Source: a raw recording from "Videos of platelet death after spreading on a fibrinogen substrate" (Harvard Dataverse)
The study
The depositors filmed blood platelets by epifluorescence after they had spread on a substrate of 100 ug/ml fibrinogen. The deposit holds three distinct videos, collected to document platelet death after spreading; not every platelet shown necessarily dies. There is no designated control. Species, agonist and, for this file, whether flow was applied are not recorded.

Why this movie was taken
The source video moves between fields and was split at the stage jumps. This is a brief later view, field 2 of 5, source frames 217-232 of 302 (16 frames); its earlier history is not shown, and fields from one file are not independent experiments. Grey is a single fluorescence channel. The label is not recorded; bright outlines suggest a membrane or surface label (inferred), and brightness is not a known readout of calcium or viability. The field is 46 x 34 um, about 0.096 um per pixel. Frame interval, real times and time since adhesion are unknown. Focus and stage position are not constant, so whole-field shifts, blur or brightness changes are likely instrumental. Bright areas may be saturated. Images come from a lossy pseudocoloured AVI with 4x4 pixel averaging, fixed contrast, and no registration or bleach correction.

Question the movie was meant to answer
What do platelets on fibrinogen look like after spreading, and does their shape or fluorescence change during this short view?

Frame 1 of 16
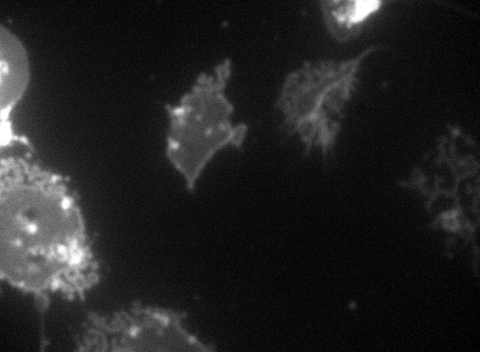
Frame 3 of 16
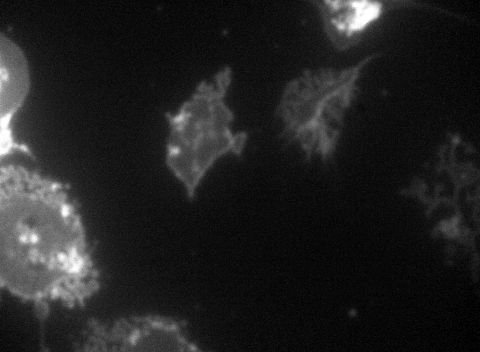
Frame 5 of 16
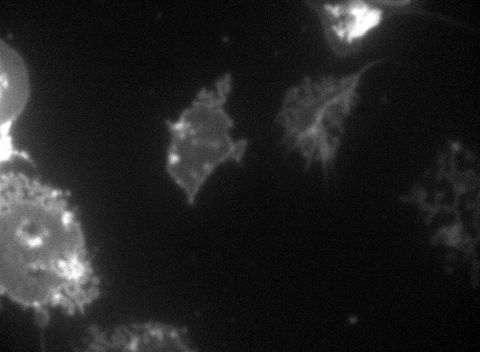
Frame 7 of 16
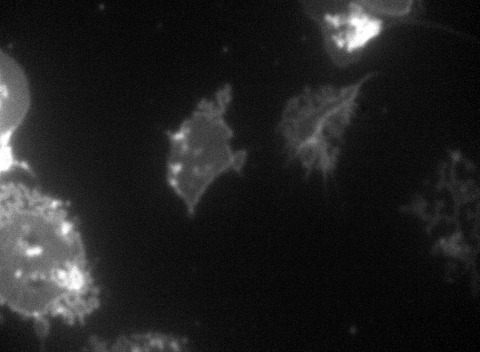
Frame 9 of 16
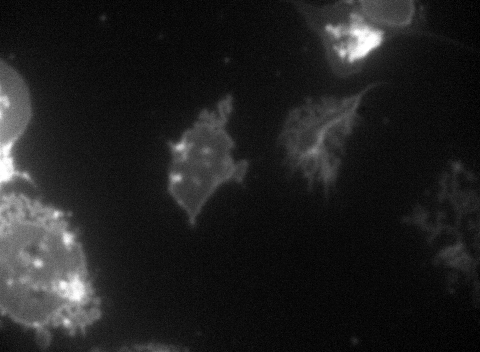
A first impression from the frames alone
The lacy fringe lies outside a sharp rim, like a membrane footprint left by the cell edge. Seen: a smooth, sharply bounded body edge, partly drawn as a bright line, separates the even interior from the mesh of loops and beads. The mesh keeps its pattern while bodies inside the rim move, and part of the margin has no broad mesh. Inference: the mesh may be adherent membrane left behind as the edge withdrew, rather than active lamellipodium or vesicles being shed. Why it covers only some sectors is unexplained. The withdrawal itself is not seen.

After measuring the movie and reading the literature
Static lacy fringe around a spread platelet
A spread platelet carries a motionless lacy fringe outside its smooth body, and in a sister movie one other platelet turned from a smooth sheet into similar lace roughly where it lay, so the fringe may be membrane left on the surface, but no fringe was filmed forming around a surviving body.

What could not be tested comes first. The claim that the lace was left by a withdrawing edge needs film of that withdrawal, or actin, bleaching and depth data; none exists in the deposit. I looked for a fringe forming around a surviving body and saw it in 0 of the 4 fringed platelets that I measured.

The observation itself holds. The large platelet at the left has a smooth body with a bright edge and, over part of its circumference, a lacy fringe about 2.5-3 um wide. With drift removed, the upper lace keeps its pattern (0.94-0.98 with frame 1); the lower-right lace does so to frame 8 (0.90-0.97), drops to 0.77 in frame 9, and then leaves the picture. Bodies inside the rim move, as the frames and SD map show; the lower interior correlation (0.61-0.79) is weaker evidence, because a quiet interior patch is as low (0.50-0.67). There is no dark gap at the fringe root, and epifluorescence cannot tell whether lace continues beneath the body.

All 4 measured fringes are static: this one, two in scipping_field3 and one in scippingflow_field1. Fringes beside smooth bodies occur in 3 of 5 other movies, from 2 of 3 files, and are absent in two. That speaks against active protrusion, though frame intervals are unknown.

One event bears on origin. In scippingflow_field1 a mostly smooth spread platelet becomes mesh between frames 13 and 14, roughly where it lay, while bright material gathers in a core. Correlation with the new mesh is 0.39-0.46 before and 0.86-0.94 after, to frame 152. So in 1 cell lace came from an already spread sheet. Limits: it was the whole cell, leaving no rimmed body; part of it was textured beforehand; neighbours also changed more than usual at that step, so a time gap or disturbance is possible; and my outline overlap is weak because the masks nearly fill the box. Sharpness was unchanged. Several neighbours later lost rims and bright bodies without making lace.

I give left-behind membrane about 55% and in-place perforation about 28%. Compression and pixel averaging can merge loops and beads, but not make a pattern that follows the cell. Why only some sectors carry lace is unexplained.

The record describes none of this. The nearest paper opened is the footprint of death (PMC12528690), where apoptotic cells of other types retract and leave anchored membrane. What is left as new is a possible platelet case, with one filmed conversion. Filming spreading platelets from the start with membrane and actin markers would decide whether the outer limit of the lace is the earlier spread edge.

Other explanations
A. Sheet perforated or fragmented in place, still continuous with the body, no edge withdrawing: about 28%. For: in the 1 filmed event the outline stayed roughly in place; no dark gap at the fringe root. Against: bright material gathered in a core; sharp inner rim. B. Shed vesicles or debris, or blebs deposited outward: about 8%. For: bead-like pieces. Against: the filmed mesh appeared inside the former cell area. C. Active lamellipodium or filopodia: about 6%. Against: 4 of 4 fringes static; limited by unknown frame interval and short clips. D. Optical or processing artefact: about 3%. Against: pattern follows the cell through about 63 px of drift by frame 13 and is visible in single frames.

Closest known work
Nearest opened: PMC12528690 (passages), footprint of death. Same: a dying adherent cell retracts and leaves membrane anchored to the substrate. Differs: apoptotic cells of other types; footprint F-actin rich, later rounding into vesicles; passages read did not mention platelets; here there is no actin or death marker and the mesh persisted. Left as new: the platelet case and one filmed sheet-to-lace change. Not opened (abstracts): PMC13385270, platelet tethers stay anchored to leukocytes or endothelium while the body detaches under flow; not a lace on fibrinogen. PMC11900186 and PMC7617726, migrasomes on retraction fibres of migrating cells. Opened, nothing matching in passages read: PMC6012506 (collagen-stimulated ballooning and procoagulant spreading, fibrinogen spreading as area), PMC3445795 (PS exposure on fibrinogen), PMC10877441.

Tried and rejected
Chained phase-correlation registration failed after frame 6 and gave false fringe variability; replaced by template matching. Apparent loss of mesh correlation after frame 81 in the sister movie was drift beyond the search window; a wider window gave 0.86-0.90. Outline overlap was dropped as main evidence, because low thresholds fill the box. Looked for fringe formation: scipping_field1 frames 70-90, a faint outline appears and a clump blurs, no mesh; scippingflow_bad, only short spikes and a narrow margin; scippingflow_field1 frames 109-112, neighbours lose rims and bright bodies without new mesh. Processing: 4x4 averaging and lossy compression can merge fine loops and beads and soften edges, but would not make a pattern that moves with the cell; main-movie frames are not time-averaged, and the lace is visible in single frames. Epifluorescence is a projection: the sharp rim could be the edge of a body lying over lace that continues beneath it; this was not testable. Excerpting removed this field's history, and an unrecorded time gap at the 13 to 14 step of the sister movie cannot be excluded.

